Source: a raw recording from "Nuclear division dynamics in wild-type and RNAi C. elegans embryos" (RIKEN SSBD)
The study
A collection of 3D time-lapse DIC recordings of early C. elegans embryos, either wild type or with one gene silenced by RNAi, made to measure nuclear division dynamics.

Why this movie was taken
It is one recording of many, not chosen for what it shows, and may be uneventful. The embryo was treated with RNAi against sas-4 (F10E9.8), which from general knowledge encodes a centriole protein; how strongly it was silenced here is not stated. The listing includes another sas-4 RNAi embryo and several wild-type (N2) embryos. Imaging is label-free DIC: no fluorescent marker, and grey levels show optical relief, not a molecule. The six panels are six focal planes of the same embryo, 3.5 µm apart, in reading order (top row, then bottom row), so a nucleus can pass from one panel to the next. Scale 0.158 µm per pixel. There are 179 frames, 40 s apart, from 0 to 118.7 min; time since fertilisation is not recorded and anterior is not marked. Each frame was shrunk and divided by its median brightness, so overall brightness changes cannot be interpreted. 28 frames are missing and appear black; this is not biological.

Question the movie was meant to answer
When, where and how do nuclei and cells divide in an early embryo after sas-4 RNAi, and does this differ from wild type?

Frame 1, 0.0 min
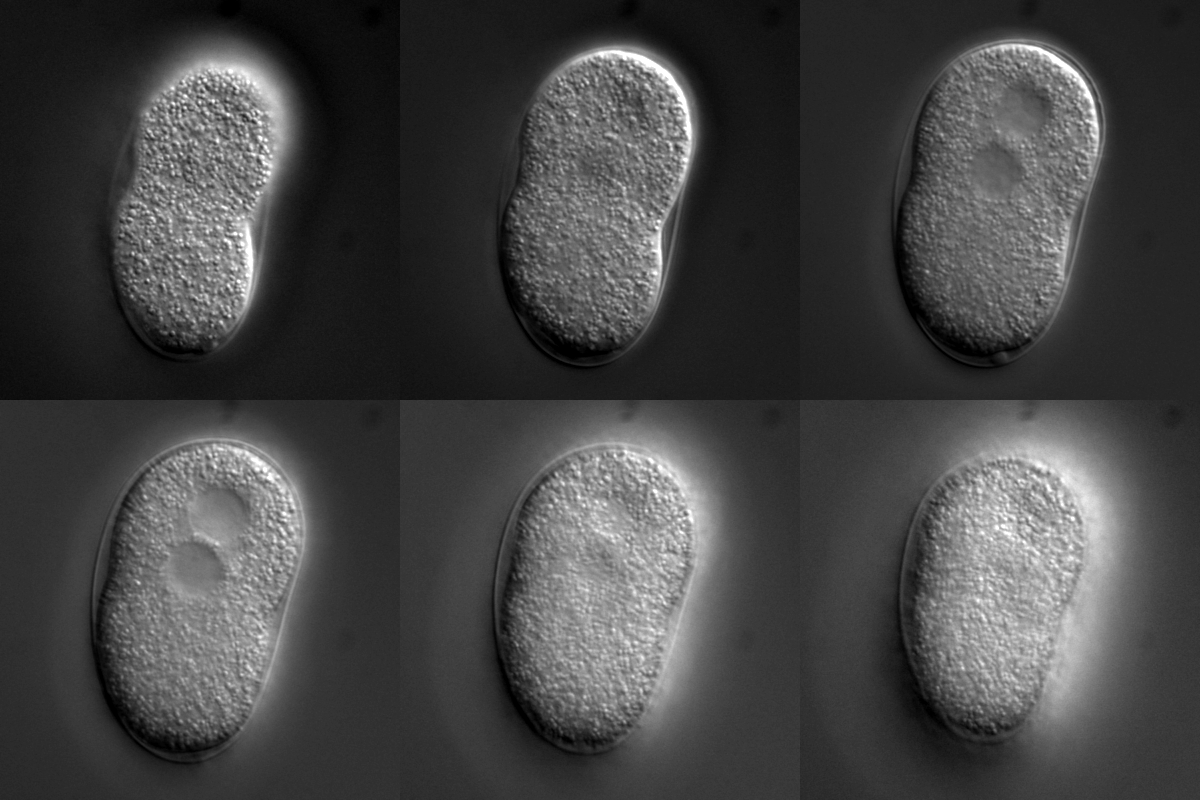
This is a one-cell C. elegans zygote in its eggshell, with maternal and paternal pronuclei that have not yet fused their genomes. DIC shows each as a smooth disc because the nucleus excludes the yolk granules that roughen the cytoplasm.

Normally the sperm brings in a pair of centrioles. These recruit pericentriolar material and become two centrosomes, whose microtubules draw the maternal pronucleus to the paternal one and then build the first spindle. Each centriole must then template a daughter, which requires SAS-4. In other work, loss of maternal SAS-4 often spares the first division, because the sperm's two centrioles can still supply two poles, but the next cells inherit one centriole each and form monopolar spindles. Partial depletion can also shrink centrosomes. This recording can test whether, and when, spindle assembly fails.

The zygote is now at late pronuclear migration: both pronuclei are large and nearly touching in one half of the cell, with no spindle yet. Shallow opposing indentations near mid-length are probably the pseudocleavage furrow, a transient contraction of the polarising cortex. The pronuclei normally meet posteriorly, so their half is probably posterior and the outer one paternal. A small body at the opposite pole, probably a polar body, fits this. Nothing yet distinguishes this embryo from wild type.

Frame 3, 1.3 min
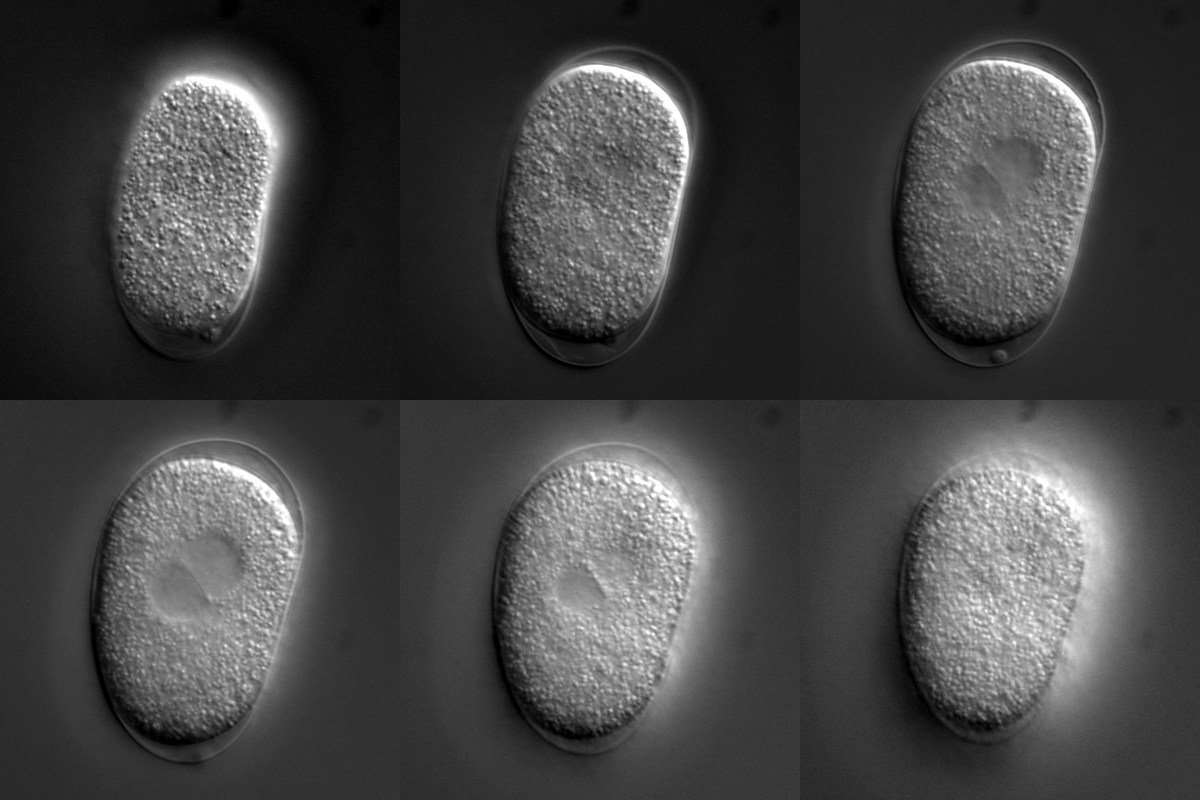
The zygote's two pronuclei have met and are being carried together toward the cell centre, while turning. They were almost touching; now they press against each other along a flattened, oblique interface, and the pair has moved several micrometres to near mid-length. The line joining them has swung from nearly along the long axis to oblique. This is probably centration and rotation: dynein pulling on microtubules from two centrosomes, normally sited at the ends of the interface, moves the complex and turns the future spindle toward the long axis. The centrosomes themselves are not clearly resolved.

The furrow disappeared without dividing the cell, confirming it as pseudocleavage. The cortex has rounded up and drawn back from the eggshell at both ends, leaving the probable polar body in one gap.

Such movement suggests the sperm-derived centrosomes organise working asters, as expected if SAS-4 loss spares inherited centrioles. Both pronuclei still have distinct outlines, so no spindle is visible yet.

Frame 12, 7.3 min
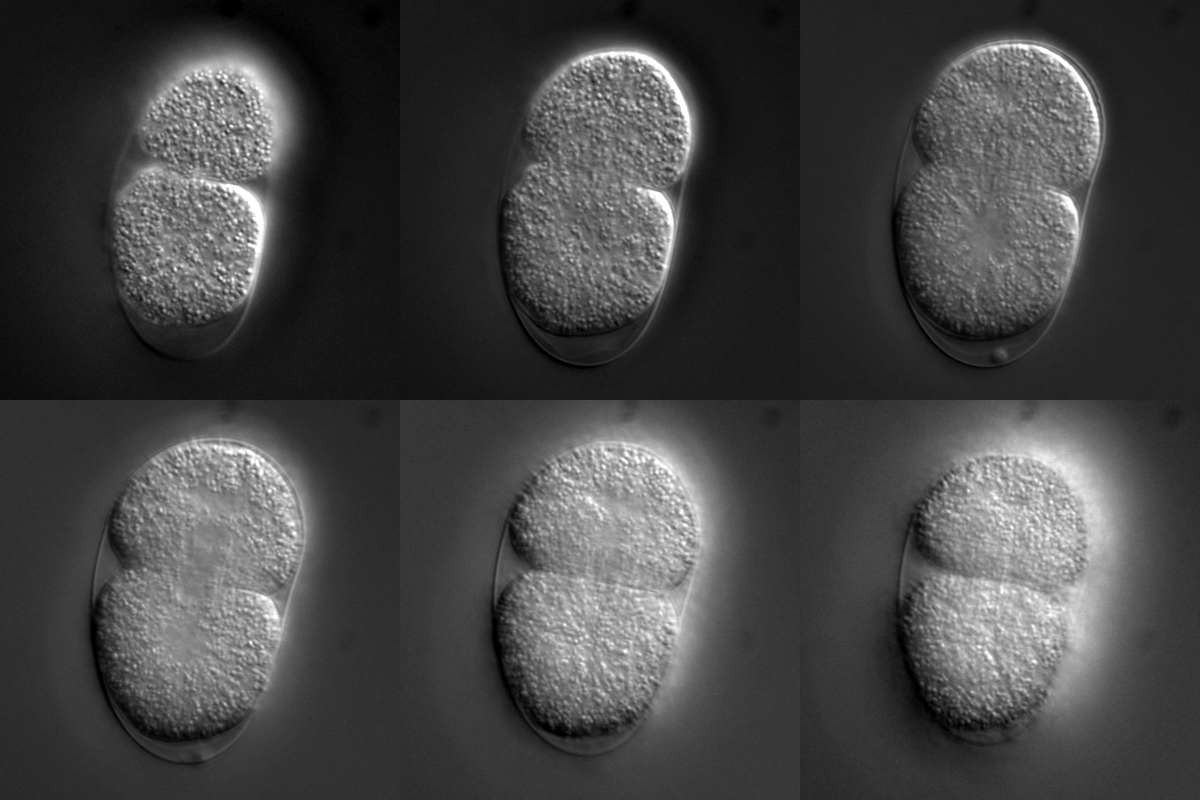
The zygote has built a bipolar spindle and is now finishing its first cytokinesis. The pronuclear outlines were gone by 3.3 min, consistent with envelope breakdown. By 5.3 min a granule-poor spindle region stretched along the long axis, so the rotation succeeded. Furrowing then followed quickly: deep by 6.7 min, it now separates the cell at its outer focal planes, leaving a central bridge crossed by fine fibres, probably midzone microtubules.

Two clear astral centres, one in each half, with yolk granules in radial rows around the anterior one, show that two working poles formed. The probable posterior centre looks flattened, as the posterior centrosome does in wild type when cortical pulling is stronger there. The furrow leaves that half smaller, supporting the earlier axis assignment: large AB, small P1.

A normal-looking first division fits poles supplied by sperm centrioles, but weak RNAi would look the same. Whether each daughter can make two poles is the informative test. Chromosomes are not resolved.

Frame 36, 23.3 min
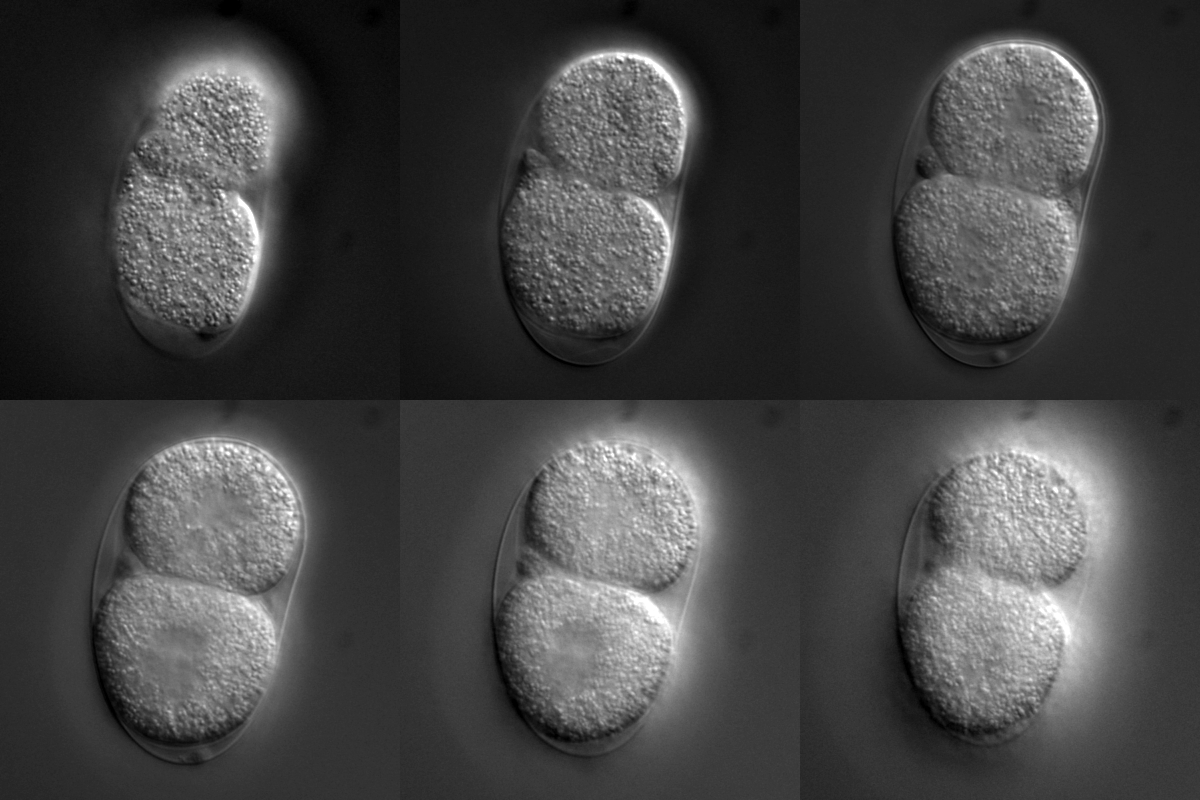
AB and P1 have completed an interphase and passed into their second mitosis, but neither has made two daughters. By 10.0 min each cell had rebuilt a nucleus, which then swelled. AB's outline was already indistinct at 18.0 min, while P1 still held a large, round nucleus that had shifted several micrometres through the focal planes; by 20.7 min it too had lost its clear outline. AB entering first matches the usual AB-before-P1 order and supports the axis assignment: AB is the larger cell at the polar-body end.

Each cell now contains a single compact granule-poor region rather than a clear pair of astral centres. AB lost its nuclear outline over five minutes ago, yet shows no furrow through its centre; a normal AB would usually be dividing by now. This fits a monopolar spindle around one inherited centriole, but a slow spindle or one viewed end-on remains possible. P1 entered too recently to judge.

A small bleb appears between AB and P1 at 21.3 min and is larger by 23.3 min. In embryos with monopolar spindles after zyg-1 RNAi, persistent blebs at this boundary mark the start of cortical contraction (PMC13104992), so AB may already be leaving mitosis.

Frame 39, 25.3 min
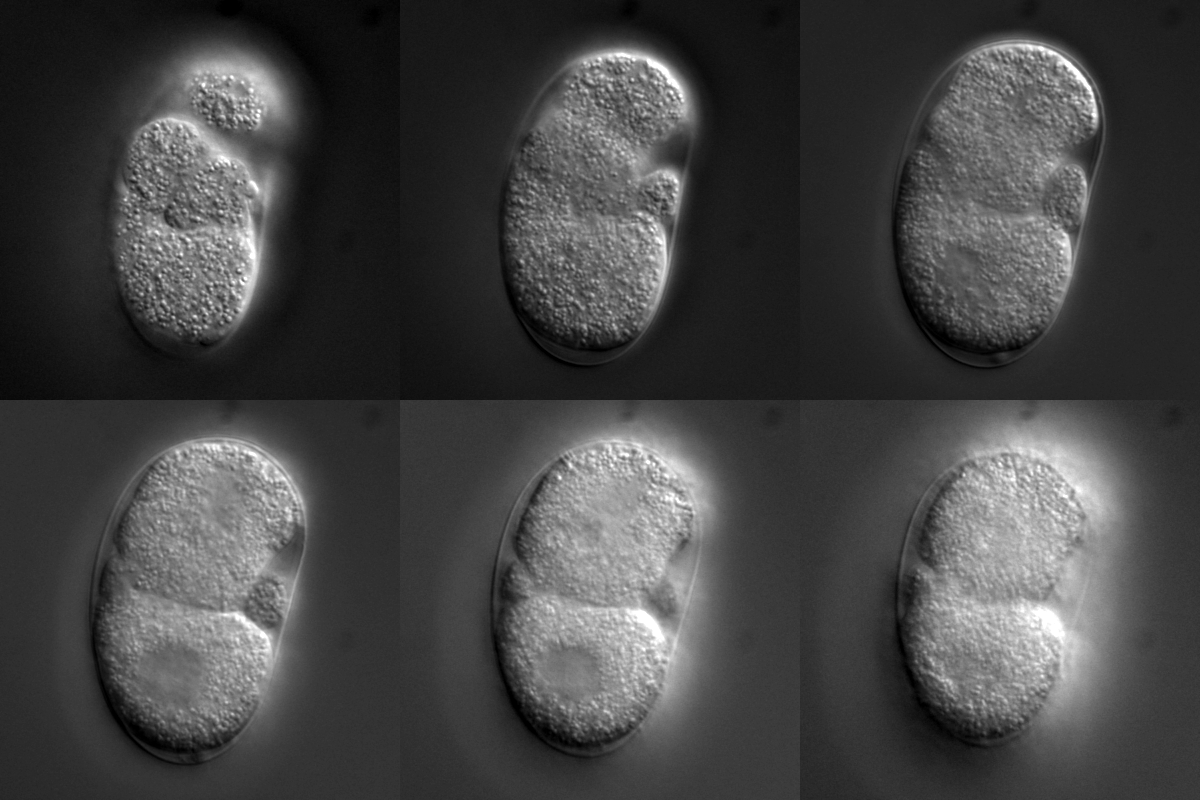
AB is contracting its cortex as though attempting cytokinesis, about six minutes after its nuclear outline faded, so it is probably leaving mitosis. The bleb at the AB–P1 boundary has been joined since 24.0 min by a second, granule-filled one on the opposite flank. Near the outermost plane, a lobe now rises over P1, leaving only a small cap of P1 exposed there. The lobe is continuous with AB along one flank and is probably an extension of AB, although its ownership is not certain; a cleft is beginning to cut across its base from the other side.

AB's interior shows one compact, round clear region in the deeper planes, lying away from this lobe. Its edge is becoming more even, as expected if a nuclear envelope is closing around chromosomes that never separated. A furrow cutting off cytoplasm to one side of a single nuclear region would fit a single aster better than two poles and a midzone.

P1 is also losing its mitotic roundness: it spreads against AB and one flank becomes irregular, about five minutes after its own nuclear outline faded. It has no clear pair of poles, but its exit is too recent for its nuclei to show the outcome. The delay before contraction is compatible with a checkpoint response to a monopolar spindle, although attachment cannot be seen here.

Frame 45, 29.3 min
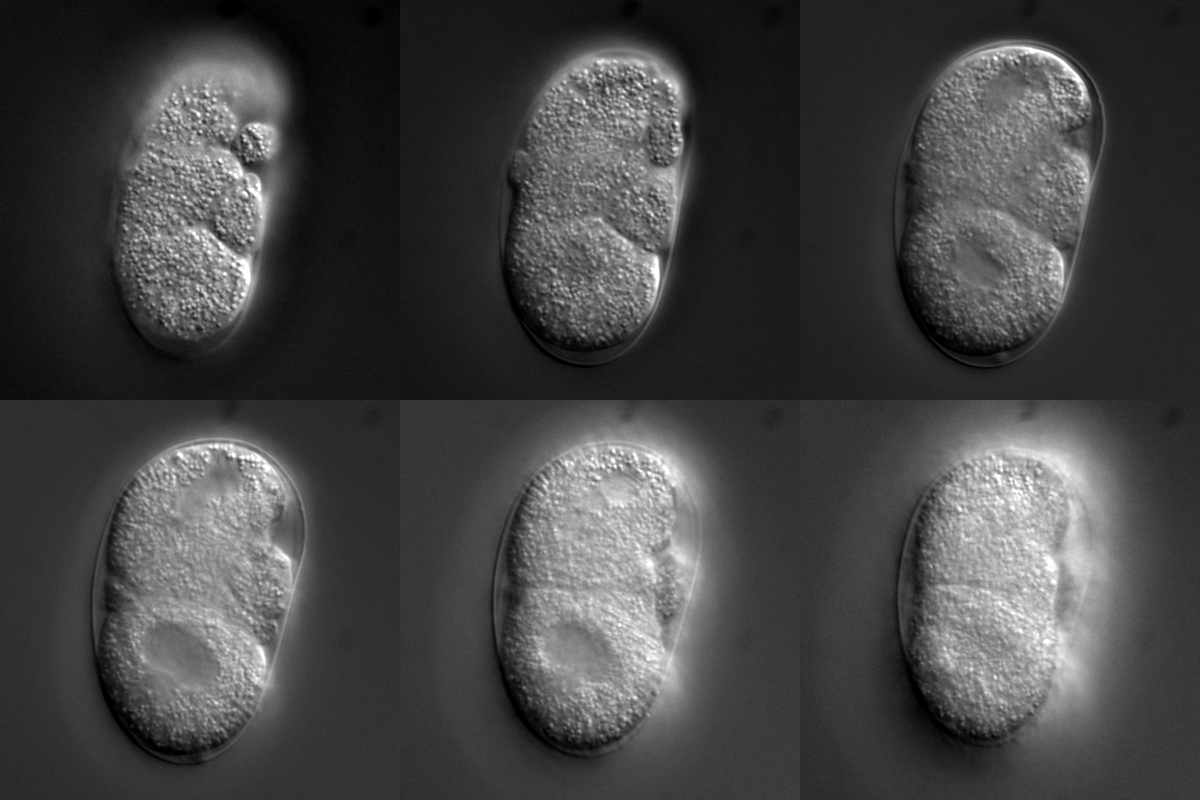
AB has failed cytokinesis and rebuilt one nucleus. From about 26 to 28.7 min a deep furrow in the outer planes cut off a middle lobe, which lacks a visible nucleus, from AB's anterior part. By 29.3 min the furrow has opened along one flank, so it is regressing. At 28 min the anterior part alone had only about three quarters of AB's earlier sectional area, so the middle lobe most likely belongs to AB. Without two asters and a midzone between them, a furrow often cannot be stabilised, which would explain the retreat.

AB's single clear region has meanwhile grown into a smooth oval of roughly 11 by 8 µm with increasingly sharp edges, similar in size to its nucleus before mitosis. This looks like an interphase nucleus containing unseparated chromosomes, not a spindle still held in mitosis. It makes the end-on bipolar spindle unlikely and favours a monopolar one, though the pole itself is not resolved.

P1 has also finished mitosis without dividing. Irregular smooth patches appear near its posterior cortex from about 28 min and enlarge, probably as envelopes re-form around several chromosome groups. Its cortex pinches out a small granular lobe on one flank, and deeper planes still show one continuous P1.

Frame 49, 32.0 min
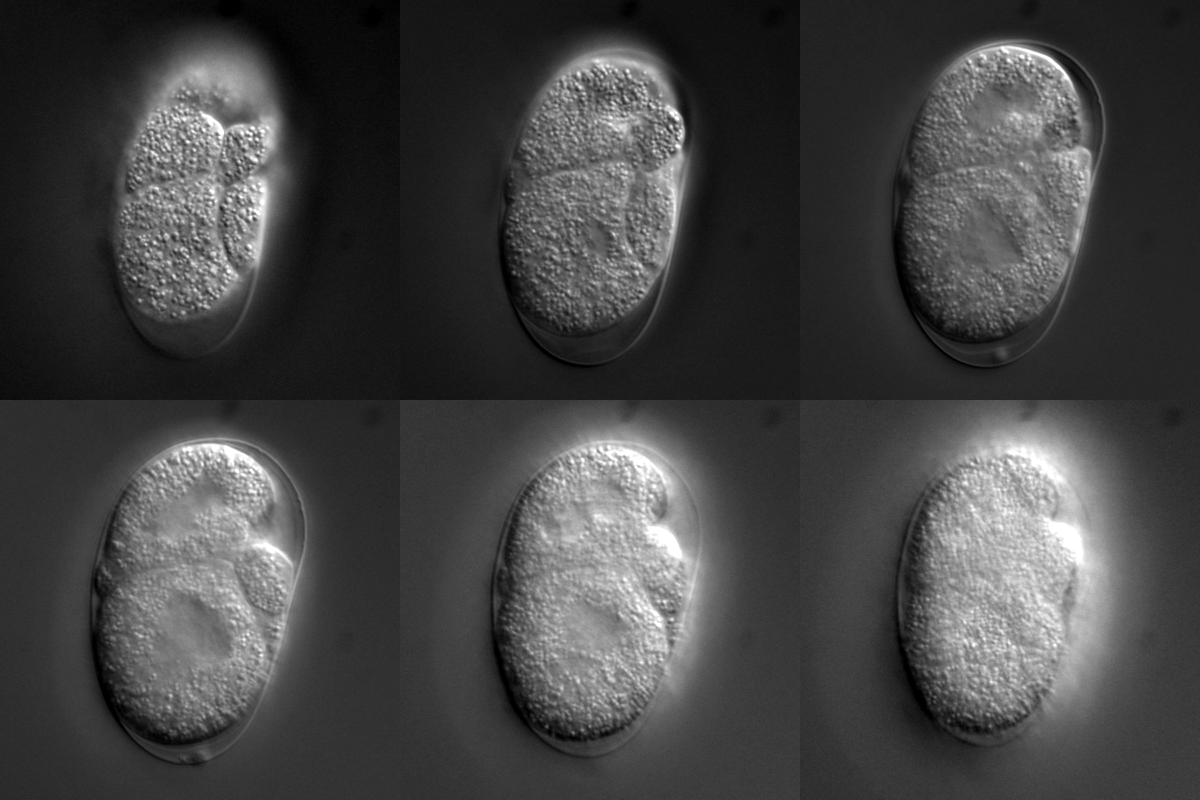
AB has fully reabsorbed its failed furrow and is already approaching another mitosis. By 30.0 min the line between the middle lobe and AB's anterior part has vanished, and AB again meets P1 at about the position it had before contraction. AB's sectional area returns to its value at 20 min, confirming that the middle lobe opened back into AB; fusion with P1 is not needed to explain the sudden change of boundary.

AB's one nucleus was large and sharply outlined at 30.0–31.3 min. By 32.0 min it has become angular and its edge is blurring, while AB rounds and draws away from the anterior eggshell. These changes suggest that the nuclear envelope is about to break down after an interphase of only about seven or eight minutes. Failed chromosome segregation has therefore not stopped AB's cycle.

P1 is undivided and in interphase. Its smooth patches enlarge, and by 32.0 min at least two lie side by side, supporting envelopes around several irregular chromosome groups rather than two orderly daughter nuclei. Two granular lobes remain along one flank, one beside P1 and one beside AB; which cell each is connected to cannot be resolved.

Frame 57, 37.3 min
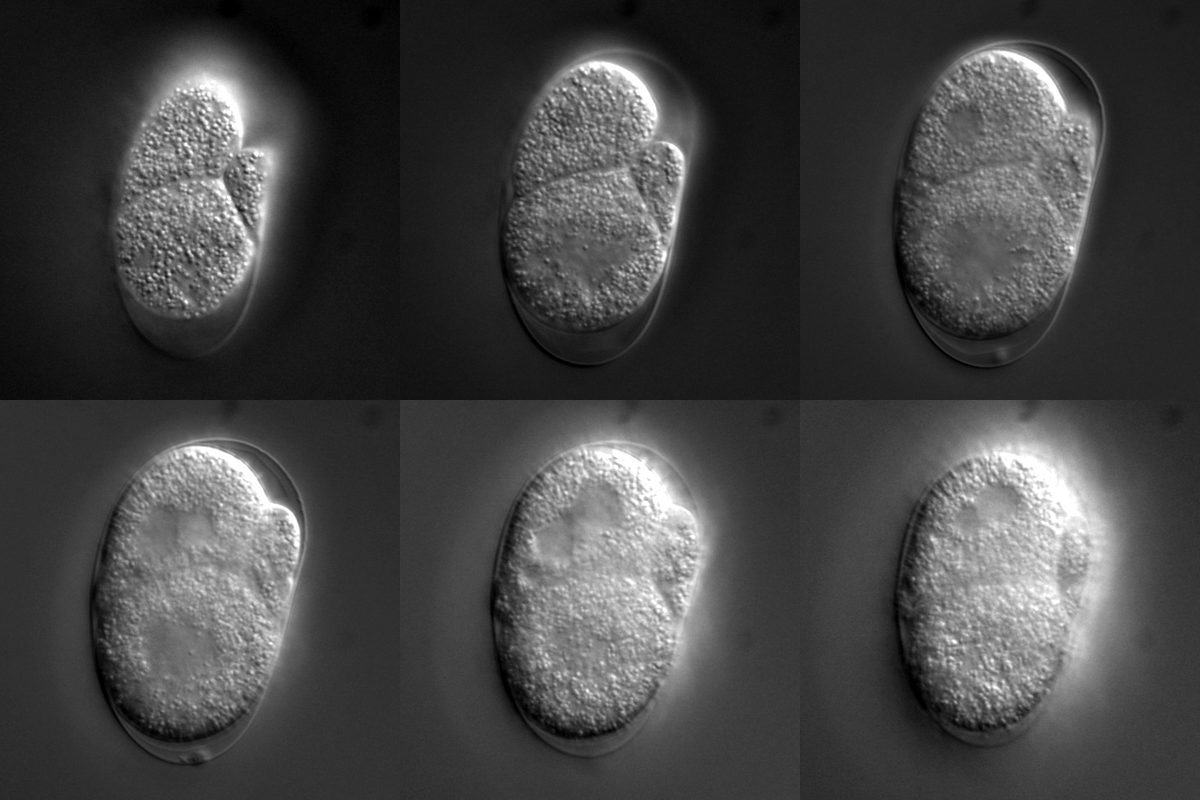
AB is in mitosis again, still without two visible poles. Its nucleus lost a clear outline at about 33 min and gave way to a broad, single granule-poor area with diffuse edges inside a rounded cell. Some four minutes later there is still no furrow and no second clear centre. This would fit another monopolar spindle, as expected if AB's inherited centriole did not duplicate, but the pole itself is not resolved.

P1 is in interphase as an undivided cell with abnormal nuclear material. Its irregular smooth patches become rounder, sharper discs at about 34 min, then swell and mostly shift several micrometres to deeper planes. By 37.3 min an uneven, apparently lobed clear region and at least one separate smaller one lie there. This is expected if nuclear envelopes formed around unseparated or scattered chromosomes, although DIC cannot show DNA content. P1's cortex has smoothed. Of the two lateral granular lobes only one remains distinct beside the boundary; the other probably merged with it or was reabsorbed.

AB therefore remains ahead of P1, as in their first shared cycle. Their different states and the persistent boundary argue that they are still separate cells.

